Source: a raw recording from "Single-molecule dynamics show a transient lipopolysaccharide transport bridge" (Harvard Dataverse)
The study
The authors film single dye-labelled subunits (LptA, B, C, D or E) of the machinery that carries LPS from inner to outer membrane in bacteria (inferred to be live Escherichia coli), under several perturbations.

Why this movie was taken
It is one of many in an arabinose series (doses labelled 0, 1, 5, 15, 30; concentrations unknown) inducing LptC(G153R), a mutant with disrupted LptA binding. This is dose 15. Yellow to white: labelled LptC, an inner-membrane-anchored subunit (tag and dye unknown), by TIRF, which lights only the cell side next to the coverslip. Blue: cell bodies from one inverted phase-contrast still taken about 25 s earlier and repeated in every frame, so it cannot show change and may be offset. 150 frames, 0.10 s apart, 0 to 15.2 s of a 51 s recording; no stimulus during it. Spot-rich 30.7 µm square crop, 0.080 µm per pixel, smoothed, static background subtracted, fixed contrast; no bleach or drift correction. Spots can vanish by bleaching, blinking or leaving the lit zone; some may be dye on the glass. Brightness and spot counts are not comparable between movies.

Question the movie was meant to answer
How do labelled LptC spots behave over time, staying in place or moving, in cells induced to make LptC(G153R)?

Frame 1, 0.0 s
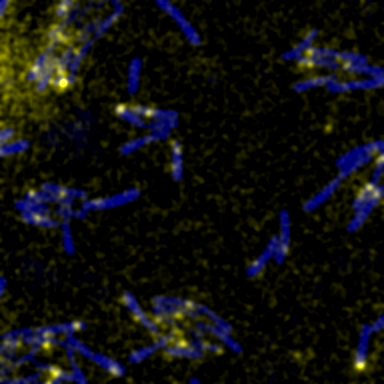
These rod-shaped bacteria, presumably E. coli, must carry newly made LPS from the inner membrane across the periplasm to the cell surface. In other work, the ATPase LptB with LptF and LptG extracts LPS and passes it to the periplasmic domain of LptC, which is anchored by a single transmembrane helix; LptA then links LptC to LptD/E in the outer membrane. A complete bridge should keep LptC in one small patch, because outer-membrane proteins barely spread: the receptor FepA is confined to about 0.18 µm in radius (PMC5147803). Unbridged LptC, alone or still with LptB, F and G, could wander farther in the fluid inner membrane, though TonB, an inner-membrane protein, is itself confined to about 0.27 µm there. LptC(G153R) binds LptA poorly, so inducing it tests whether losing that link frees LptC. The background does not say whether the dye marks the mutant itself or another LptC copy.

At the start, labelled LptC appears as sparse, separate spots on the cells, some along the sides and several near cell ends, while some rods show none on the side lit by TIRF. The brightest spot, in a crowded cluster within a diffuse haze, could hold several molecules or be dye aggregate, and an isolated faint spot away from any cell is probably dye on the glass. Compact spots are compatible with bridged LptC, but one frame cannot separate held molecules from slowly moving ones; only their persistence in place will.

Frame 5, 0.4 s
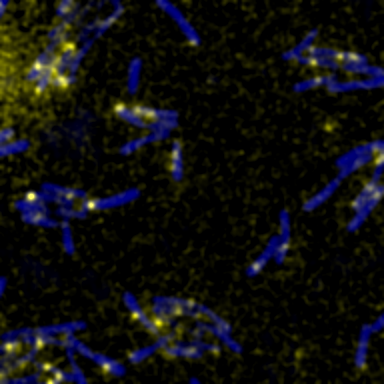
LptC already behaves in more than one way on these cells. Some copies look held: a spot at a cell junction in the middle-left group tightens from a faint smear by 0.1 s and then stays put, while one on a neighbouring cell keeps its place and brightens. A free single-helix protein in the inner membrane, at roughly 0.1 µm²/s (a typical value from other work), would wander about 0.4 µm in this time, so these copies are probably tethered, perhaps by intact bridges, though 0.4 s is too short to exclude slow diffusion or confinement at a pole.

Other copies are less steady. In one short isolated rod, LptC is a compact spot near one end only at 0.1 s, then a weaker streak along the cell, as expected if molecules move during the exposure. Its path cannot be followed, so blinking remains possible. A bright spot at another cell's tip fades in place after 0.2 s, which bleaching or departure from the lit zone could explain as well as release.

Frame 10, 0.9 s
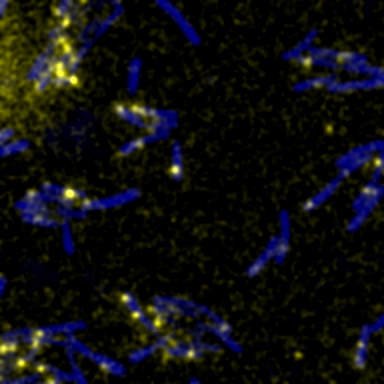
LptC keeps switching between compact and spread-out states. In the short isolated rod, the weak streak fades to a faint, patchy signal, then a single compact spot forms by 0.8 s and brightens at 0.9 s, at the opposite end from the one lit at 0.1 s, about 2 µm away. A mobile LptC could cross the cell in this time, but a weaker second spot was already present nearer the newly lit end at 0.1 s, so a different copy drifting there and slowing is at least as likely. Capture by a bridge, a pause at the curved cell end and a second dye switching on would look alike.

The two copies I called held in the middle-left group dim where they are by 0.7 s, without visibly travelling, while a third spot between them persists, dips and then becomes the brightest there. Their holding is therefore shown for only a few tenths of a second. A presumed glass-bound spot away from any cell also keeps its place while its brightness varies, so dimming alone cannot be read as LptA bridges releasing LptC; bleaching, blinking or drifting out of the lit zone remain equally possible.

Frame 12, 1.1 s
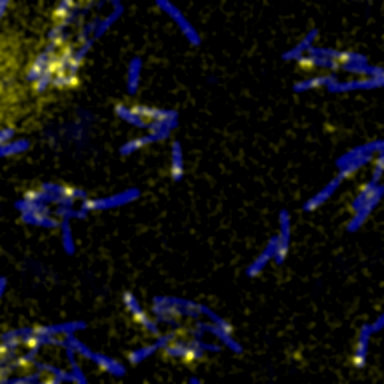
LptC is still found at the same few sites, which changes how the earlier fading reads. In the middle-left group, the two copies that had dimmed are visible again where they were: the one on the left-hand cell sharpens at 1.0 s, and the one at the cell junction is compact by 1.1 s. The spot between them stays put while weakening. Return to the same place favours blinking, or small excursions out of the lit zone, over release from LptA, although a second LptC arriving at a favoured site would look similar. In the short isolated rod, LptC stays near the same end but dims, extending its stay there to about 0.3 s, still too short to separate bridging from polar confinement.

Other LptC looks looser. Along the upper cell of the V-shaped group, compact signal gives way to a streak, as diffusing molecules would produce, and spots in the crowded cluster rearrange too quickly to follow individually.

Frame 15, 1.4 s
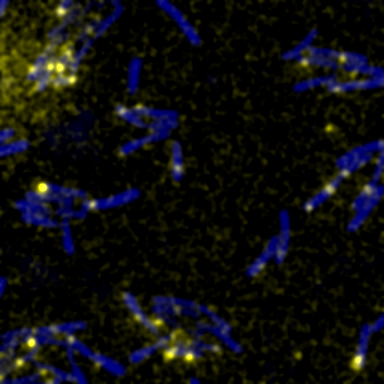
LptC at the junction of the middle-left group is still held: it stays compact in place for another 0.3 s, as a bridged or otherwise confined copy would. On the left-hand cell of that group, the copy that had reappeared fades after 1.1 s, while a bright spot appears about 1 µm away at 1.2 s and then brightens without moving appreciably. A jump that long in one frame is several times the roughly 0.2 µm expected of a free inner-membrane protein, so this is probably another LptC, or a small cluster, lighting up or entering the lit zone. The third spot, between these two, lasts to 1.3 s and is gone at 1.4 s without a visible path.

Along the upper cell of the V-shaped group, the streak condenses into a compact spot at 1.2 to 1.3 s, then dims: perhaps a brief capture, or simply one molecule outshining moving neighbours. In the short isolated rod, LptC weakens and spreads slightly inward from its end, which favours loose polar confinement over firm bridging.

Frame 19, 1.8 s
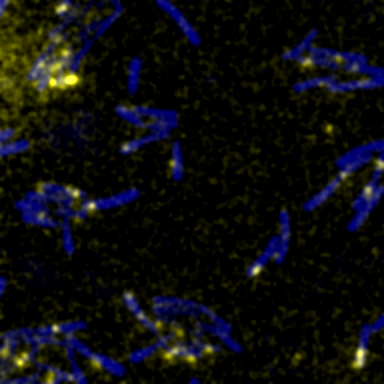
On the left-hand cell of the middle-left group, the bright LptC drops to a faint smear within one frame after 1.4 s, with no visible path away. That suggests bleaching, blinking or fast exit from the lit zone; unbridging and sliding along the membrane would more likely leave a moving spot. At the cell junction, LptC dims at 1.6 to 1.7 s while shifting about 0.3 to 0.4 µm, then is bright again near its old place at 1.8 s. This site has now been used for over a second, but a copy that slips and comes back suggests loose local confinement more than a rigid tether. The site between them also lights up again, first as a streak, then compact.

A new LptC spot holds for about 0.3 s at the free tip of the V-shaped group's lower cell, where bridging and polar confinement look alike. In the short isolated rod, LptC alternates between compact and streaked, shifting slightly inward, so it still looks loosely held. The crowded cluster's lower edge brightens abruptly at 1.6 s, probably several molecules or an aggregate, so it says little about individual bridges.

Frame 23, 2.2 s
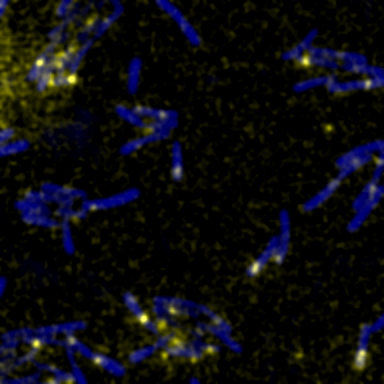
LptC shows both held and loose behaviour in this interval. At the cell junction of the middle-left group, it stays compact from 1.8 through 2.1 s before weakening near the same place, another stay of a few tenths of a second like its earlier ones, as expected of a bridged or confined copy. At the lower-left tip of the two-cell pair near the middle of the field, LptC dims and recovers at one position, which favours blinking or depth changes over release.

At the free tip of the V-shaped group's lower cell, LptC spreads slightly inward by 2.1 s and is gone at 2.2 s. Slow escape from loose polar confinement fits better than firm bridging, though bleaching could have ended it. In the short isolated rod, the mid-side spot fades and LptC becomes compact nearer the end at 2.1 to 2.2 s. This is probably mobile LptC returning, or a different copy.

The brightest signal in the crowded cluster drops sharply after 1.9 s and partly recovers in place, supporting several dyes blinking or bleaching rather than one LptC departing.

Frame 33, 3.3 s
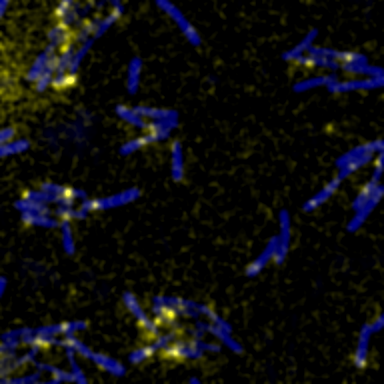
LptC at the cell junction of the middle-left group proves less fixed than it looked. From 2.3 to 2.7 s its spot slips about 0.4 µm outward along the long outlying rod, dims at 2.8 s, creeps partway back by 3.0 s, and is bright again from 3.2 to 3.3 s, about 0.4 µm from where it sat at 1.1 s. Such wandering around one neighbourhood fits loose confinement, or copies replacing one another, better than one rigid bridge. At the lower-left tip of the two-cell pair, LptC dims, sharpens at 2.8 to 3.0 s and dims again without leaving the tip, so bridging and polar confinement remain unresolved.

In the short isolated rod, LptC stays near the end until 2.4 s, spreads inward and appears toward the other end by 3.1 s, leaving only faint signal by 3.3 s. That supports mobile, poorly anchored LptC, though bleaching may have finished the loss. On the V-shaped group's lower cell, LptC holds mid-side from 2.8 to 3.3 s while softening into a streak; this position argues against purely polar holding.

Several spots light up abruptly across the middle-left group at 3.3 s, probably dyes switching on or molecules entering the lit zone.

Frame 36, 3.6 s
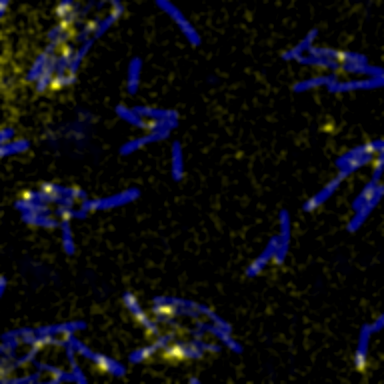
LptC shows mixed persistence, with most changes in place. In the middle-left group, the upper-cell spot fades by 3.5 s, and LptC at the cell junction, where the long outlying rod joins, holds through 3.4 s before dimming. Another copy, lit by 3.3 s where the short lower rod joins, is bright and nearly still to 3.6 s. The left-corner spot dips and brightens again at its site, while a new spot on the upper cell sharpens by 3.6 s. Such turnover over 0.1 to 0.2 s without visible paths favours blinking or passage through the lit zone; it cannot show LptA bridges opening.

On the V-shaped group's lower cell, the mid-side streak disperses by 3.5 s, weakening the case for a stable hold there. LptC appears at the upper arm's free tip for about 0.2 s, then is gone.

At the crowded cluster's lower edge, two sources about 1.3 µm apart are both visible at 3.5 s before one fades, so this is exchange of brightness between separate sources, not one LptC travelling. The presumed glass-bound spot flickers too, reinforcing that caution.

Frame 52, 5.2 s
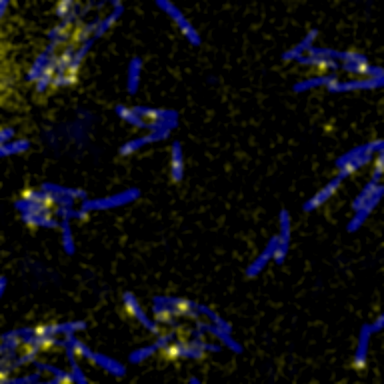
LptC keeps returning to the same few sites, though continuous occupancy is rarely seen. At the left corner of the middle-left group it fades by 4.4 s, returns at 4.6 s, dims, and is bright again at 5.2 s in the same place. A held, blinking copy or successive copies at a favoured site would both do this. Where the outlying rod joins, LptC is bright from 3.7 to 4.2 s, but about 0.6 µm closer to the group than at 3.4 s, as a second copy or a sliding one would be. That site and the junction with the lower rod both go dark after 4.2 s, by bleaching or release.

The longest stay so far is on the thin outermost rod of the right-hand group, where LptC has been lit in almost every frame since 0.1 s with a spread of only about 0.1 µm. A bridged copy would do this, as would dye on the glass beneath the cell.

On the V-shaped group's lower cell, LptC is mid-side at 3.9 to 4.1 s and at the free tip by 4.6 s. Free inner-membrane diffusion could cover that distance, but no path links the two. In the short rod beneath, LptC reappears at 4.9 s, so bleaching had not removed every labelled copy.

In the cluster bordering the haze, the brightest source lasts to 4.9 s and is gone at 5.2 s, perhaps by dye switching off; this is not evidence of unbridging.

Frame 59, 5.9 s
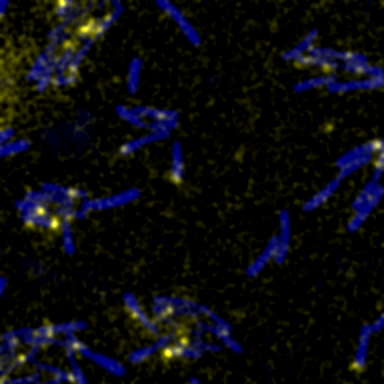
LptC now shows a loose copy and a steadier one side by side on the same group of cells. In the middle-left group, the left-corner copy fades in place and is gone by 5.5 s, just as a bright spot appears along the group's lower edge. From 5.5 to 5.9 s this LptC stays compact but creeps roughly 0.6 µm along that edge, about what a mobile inner-membrane protein could cover. A neighbour that appears at 5.7 s hardly shifts, so drift is unlikely. Probably the creeping copy lacks a bridge to the outer membrane, while the neighbour could be bridged, though 0.2 s is too short to be sure.

On the curved rod farther down, LptC persists from 5.2 s, slips about 0.5 µm along the cell by 5.7 s, then dims, also suggesting loose holding. In the short rod beneath the V-shaped group, mid-side and end signals coexist at 5.5 s before the end dominates, so separate copies may be alternating. The V's lower tip has stayed occupied in every frame since about 4.6 s, more than a second near one pole, compatible with bridging or polar confinement.

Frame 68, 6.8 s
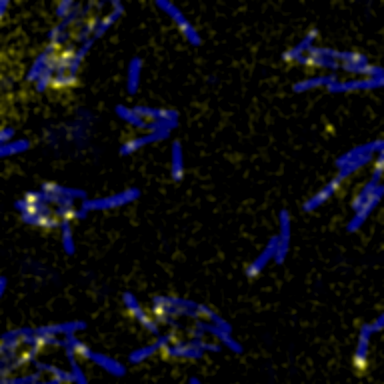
LptC molecules swap mobile and steady behaviour on the middle-left cells. The copy that crept along the group's lower edge now stays within about 0.2 µm from 5.9 to 6.5 s before fading, so it may have been captured, or the cell edge confines it. Its neighbour instead shifts roughly 0.8 µm toward the left side by 6.5 s, then lingers; this weakens my suggestion that it was bridged. The presumed glass-bound spot keeps its place, which argues against drift.

At the junction with the lower rod, LptC brightens at 6.1 s and stays compact to 6.8 s, moving only about 0.3 µm. In the lower-middle cluster, another LptC condenses on the upper cell and holds similarly. Both could be tethered, but over less than a second an unbridged copy diffusing at about 0.1 µm²/s in a narrow lit strip might spread no farther, so these stays do not settle it.

LptC also reappears at the lower-left tip of the two-cell pair by 6.5 to 6.7 s, and at the V's lower tip it shifts slightly inward. Recurrence at ends still fits polar confinement as well as bridging.

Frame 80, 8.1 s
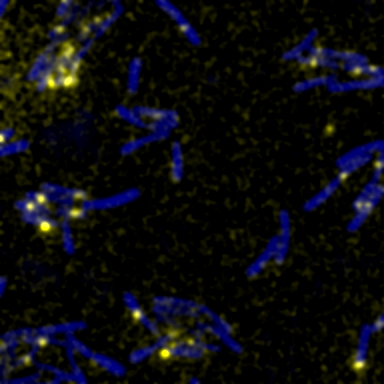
The induced cells now show LptC holds lasting over a second beside clearly looser LptC. At the lower edge of the lower-middle cluster, a spot already faintly lit at 6.5 s brightens at 6.9 s and stays within roughly 0.2 µm until 8.1 s while growing steadily stronger. A free inner-membrane protein would typically spread about twice as far, so this signal is held; but it sits in the notch just outside the cell outlines, and its growing brightness suits several dyes, so aggregate or dye on the glass competes with tethered LptC. The upper-cell copy seen holding at 6.8 s is gone from its site by 7.0 s, so that hold was brief or its dye went dark. At the junction of the middle-left group with the lower rod, LptC persists with one brief gap from 6.1 to 8.1 s, jittering over a few tenths of a micrometre, as a loosely confined copy would.

On the left side of the middle-left group, one copy stays near its place until about 7.4 s, then creeps about 0.7 µm inward by 8.1 s while the lower-edge signal stays put. That suggests loosening from a tether or confined site, not drift.

On the rod leaving the lower-left cluster, LptC spreads from a spot into a streak about 1 µm away by 7.2 s, as unbridged molecules would. The lower-right cell's persistent tip signal still leaves polar confinement possible.

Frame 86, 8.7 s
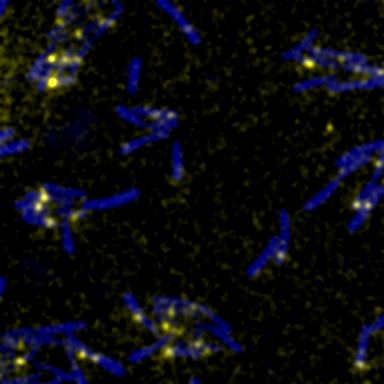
The clearest LptC hold continues: at the lower edge of the lower-middle cluster, the signal stays within about 0.3 µm, peaks to 8.4 s and weakens in place from about 8.5 s. It has now been at one site for at least 2 s. If it is bridged LptC, some copies can still engage LptA despite induction of the mutant; but its place just off the cell outline leaves an aggregate or glass-bound dye equally possible.

In the middle-left group, the left-side copy that had crept inward stops and stays compact to 8.7 s, while the lower-edge copy shifts within about 0.4 µm and dims. At the junction with the lower rod, LptC flares at 8.2 to 8.3 s and fades by 8.7 s, ending about 2.5 s of near-continuous signal there. LptC lights the near end of the outlying rod for only about 0.3 s, too briefly to call a capture.

On the rod leaving the lower-left cluster, LptC changes from a compact spot at 8.4 s to a streak and then separate patches, consistent with mobile or multiple copies. Tip signals persist on the lower-right cell and reappear on the V's lower arm, keeping polar confinement plausible.

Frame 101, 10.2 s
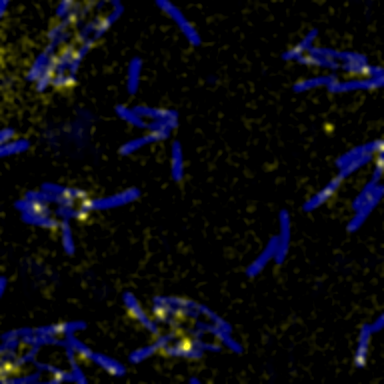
LptC signal at the lower edge of the lower-middle cluster dims without ever clearly leaving: after a dip at 8.7 s it recovers at 8.8 s, falls gradually through 9.4 s, and remains as a weak spot at the same site from 9.7 to 10.2 s. It has therefore stayed within about 0.3 µm for more than three seconds. Stepwise or gradual loss in place is what several dyes bleaching at one fixed site would give, so an aggregate or dye on the glass at the cell edge is as good a reading as a bridged LptC. The bright spot about 1.6 µm away at 10.2 s has no path linking it to that site.

In the middle-left group, the left-side and lower-edge LptC both weaken by 9.4 s; the lower edge is lit again at 9.5 s and the left side by 9.9 s, which fits blinking of held copies or replacement at favoured sites. Since other cells stay bright at 9.4 s, a field-wide focus change is unlikely. Where the outlying rod joins, LptC is back at 10.1 s after more than a second of darkness.

On the outermost rod of the right-hand group, LptC has now kept one place for about 10 s with a spread near 0.1 µm, the steadiest signal on any cell. In the short isolated rod, LptC smears at 9.2 s, is compact at the same end at 9.7 s and is gone at 10.2 s, still looking like loose polar confinement.

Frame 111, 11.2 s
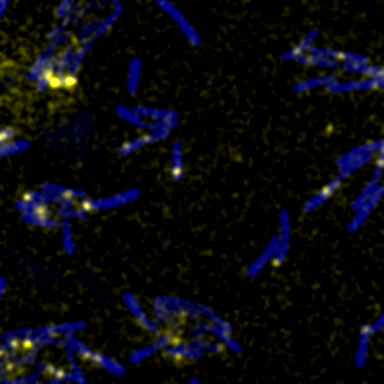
LptC at the joint between the middle-left group and the outlying rod shows a near-continuous stay of about 1 s: it remains within roughly 0.2 µm, dips at 10.7 s, then sharpens in place and persists to 11.2 s. Tethering would explain this, but a copy diffusing slowly at about 0.1 µm²/s could spread no farther in a second, and TonB, an inner-membrane protein, is confined to a similar patch (PMC5147803), so confinement at this cell end fits equally. On the group's left side, LptC fades after 10.4 s and returns near its site by 11.2 s, while LptC lighting the lower edge at 10.4 s is lost by 10.9 s without a clear path. Blinking or turnover fits better than proven release.

In the short rod beneath the V-shaped group, LptC spreads along the cell at 10.4 to 10.5 s, gathers toward the lower end by 10.9 s and is compact there at 11.2 s. This supports mobile LptC that pauses near the pole, though several copies could contribute.

At the crowded cluster's edge, two sources about 1.2 µm apart brighten together, as several dyes or aggregates would, which supports the earlier reading of separate sources.

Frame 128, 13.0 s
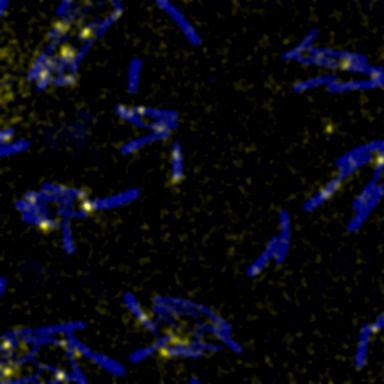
LptC on the middle-left cells mostly keeps to a few sites through this interval. At the joint with the outlying rod it dims by 11.5 s, is dark or nearly so from 11.6 to 11.8 s, then is bright again within about 0.2 µm from 11.9 to 13.0 s. With the earlier stay, this site has been used on and off for about 2.9 s, longer than an unconfined copy would linger, so tethering, replacement at a favoured site or confinement at the cell end all fit. At the lower edge, LptC appears by 11.5 s while the left-side copy is still visible, so the two are separate molecules; the lower one stays within about 0.3 µm to 13.0 s, creeping slightly along the cell, so it too is held or confined.

LptC elsewhere is looser. In the short rod beneath the V-shaped group it alternates between streak and compact end spot, finishing as patches toward both ends, so several mobile copies probably contribute. On the V itself, spots come and go without a traceable path.

The crowded cluster's edge sources weaken after 12.3 s as other sites stay lit, favouring bleaching or dark dyes over coordinated release.

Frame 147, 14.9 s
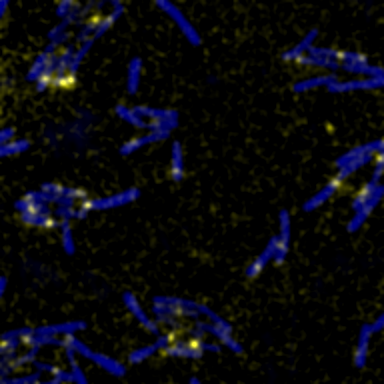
LptC at both occupied sites of the middle-left group fails within a few frames: at the lower edge after 13.1 s, and at the joint with the outlying rod after 13.2 s, where only weak signal remains. At the joint, LptC is strong again by 14.4 s, about 0.3 µm from its earlier centre, and compact there at 14.9 s, which suits a blinking confined copy or a favoured docking place. At the lower edge, LptC returns at 14.0 s nearly 1 µm farther along the cell, then creeps about 0.6 µm back toward the old site by 14.9 s, so it is a replacement or a loosely confined molecule rather than a firmly bridged one. At the left corner, LptC flares at 14.1 to 14.2 s, nearly vanishes, flares again at the same place from 14.6 to 14.8 s and gives way to patches at 14.9 s: one site switching on and off, as a blinking dye on a held copy would.

On the V, LptC near the inner corner drifts within about 0.8 µm from 13.0 to 14.6 s, slower than free diffusion would predict, so weak tethering or confinement is likely. In the short rod beneath, signal switches between ends too fast for one wandering copy, supporting several molecules.

Overall, held and loose LptC coexist, but these spots alone cannot attribute either to G153R.

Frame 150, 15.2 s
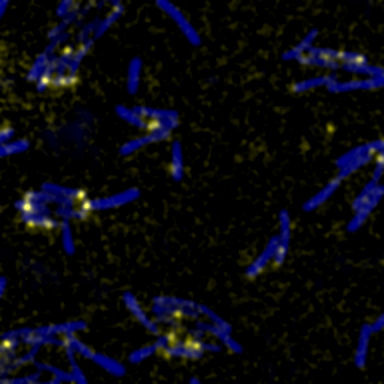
LptC on the middle-left cells is again held and loose within the same group. At the joint with the outlying rod it stays compact within about 0.2 µm to 15.2 s, so this much-reused site probably holds tethered or locally confined LptC. About 0.8 to 1 µm away, a faint streak on the upper cell condenses into a bright spot by 15.0 s and remains, as a captured or slowed molecule would; both are visible together, so they are different copies. The left-side copy shifts roughly 0.3 µm. A spot on the upper cell lasts only about one frame.

At the V's inner corner, LptC strengthens within about 0.2 µm, supporting weak tethering or confinement there. The copy where rods meet on the right-hand group smears and is gone by 15.2 s, by movement or a dark dye.

Thus LptC's mixed behaviour persists to the end; attributing the loose fraction to G153R requires comparison across doses.

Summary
LPS moves from the ATPase-driven extractor in the inner membrane through LptC and LptA to LptD/E in the outer membrane. A complete bridge should keep LptC in one small patch, while unbridged LptC could wander farther in the inner membrane. LptC(G153R) binds LptA poorly, so inducing it tests this link.

In these cells LptC did both throughout. The steadiest signal on a cell was on the outermost rod of the right-hand group, spreading only about 0.1 µm for 11 s, though dye on the glass beneath it is possible. A spot at the lower edge of the lower-middle cluster was bright from 6.9 s, faded slowly and was still faintly there at 10.2 s; it lies just off the cell outlines, so it may be an aggregate or dye on glass. At the joint between the middle-left group and the outlying rod, LptC stayed or recurred from 10.1 to 13.2 s, weakened, and was strong again from 14.4 to 15.2 s.

Looser LptC crept about 0.6 µm along the middle-left group from 5.5 to 5.9 s, then slowed. On the short rod beneath the V it alternated between streaks and compact spots. Many spots appeared or vanished in place, so blinking, bleaching and molecular replacement limit how long any copy can be followed.

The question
Partly answered. Labelled LptC is mixed, but little of it is truly still. Spots on cells that could be followed for at least 0.6 s typically shift about 0.15 µm per frame, against 0.06 µm for the presumed glass-bound spot, which also rules out drift. Only about 4% of 218 such tracks are nearly immobile. Most apparent one-second holds, including the joint (about 0.2 µm spread), are no tighter than slow free diffusion or ordinary confinement would give; TonB, an inner-membrane protein, is confined to about 0.27 µm (PMC5147803).

Nearly immobile tracks made up 4 to 6% in three dose-15 recordings including this one and 6% in one dose-1 recording, but 13 to 17% in two uninduced ones; isolated, brightness-matched spots gave the same split. That direction fits induction freeing LptC from outer-membrane bridges. It is suggestive only: recordings are few, dose 1 and dose 15 did not differ, glass-bound dye contributes, and the dye may not mark the mutant.

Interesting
1. LptC returns to particular neighbourhoods after dark gaps, notably the joint with the outlying rod (1.8, 10.2 and 15.2 s). Its position there varies by several tenths of a micrometre, and from 2.3 to 2.7 s it slid outward along the rod, so one rigid bridge is unlikely. Loose confinement or a favoured docking area would fit. Confidence is high in recurrence, low in cause. Two-colour LptC and LptD imaging, with fixed-cell blinking controls, would help separate these.

2. One LptC seems to change mobility: creeping at 5.5 to 5.9 s, then nearly still to 6.5 s; a left-side copy crept from about 7.4 to 8.2 s after a still period, then stopped again. This could be reversible capture by LptA or other Lpt partners. Confidence is low to moderate, since copies may swap. Sparser labelling with tracking, with and without LptA depletion, would test it.

3. The short rod above the V shows no clear LptC in any frame, its signal staying at background, while clustered cells carry several spots. Uneven arabinose induction is possible if the dye marks the induced copy; poor labelling or a cell lying outside the lit zone could also explain it. Confidence is high in the difference, low in the cause. A co-induced fluorescent reporter, plus a membrane dye to check depth, would distinguish them.

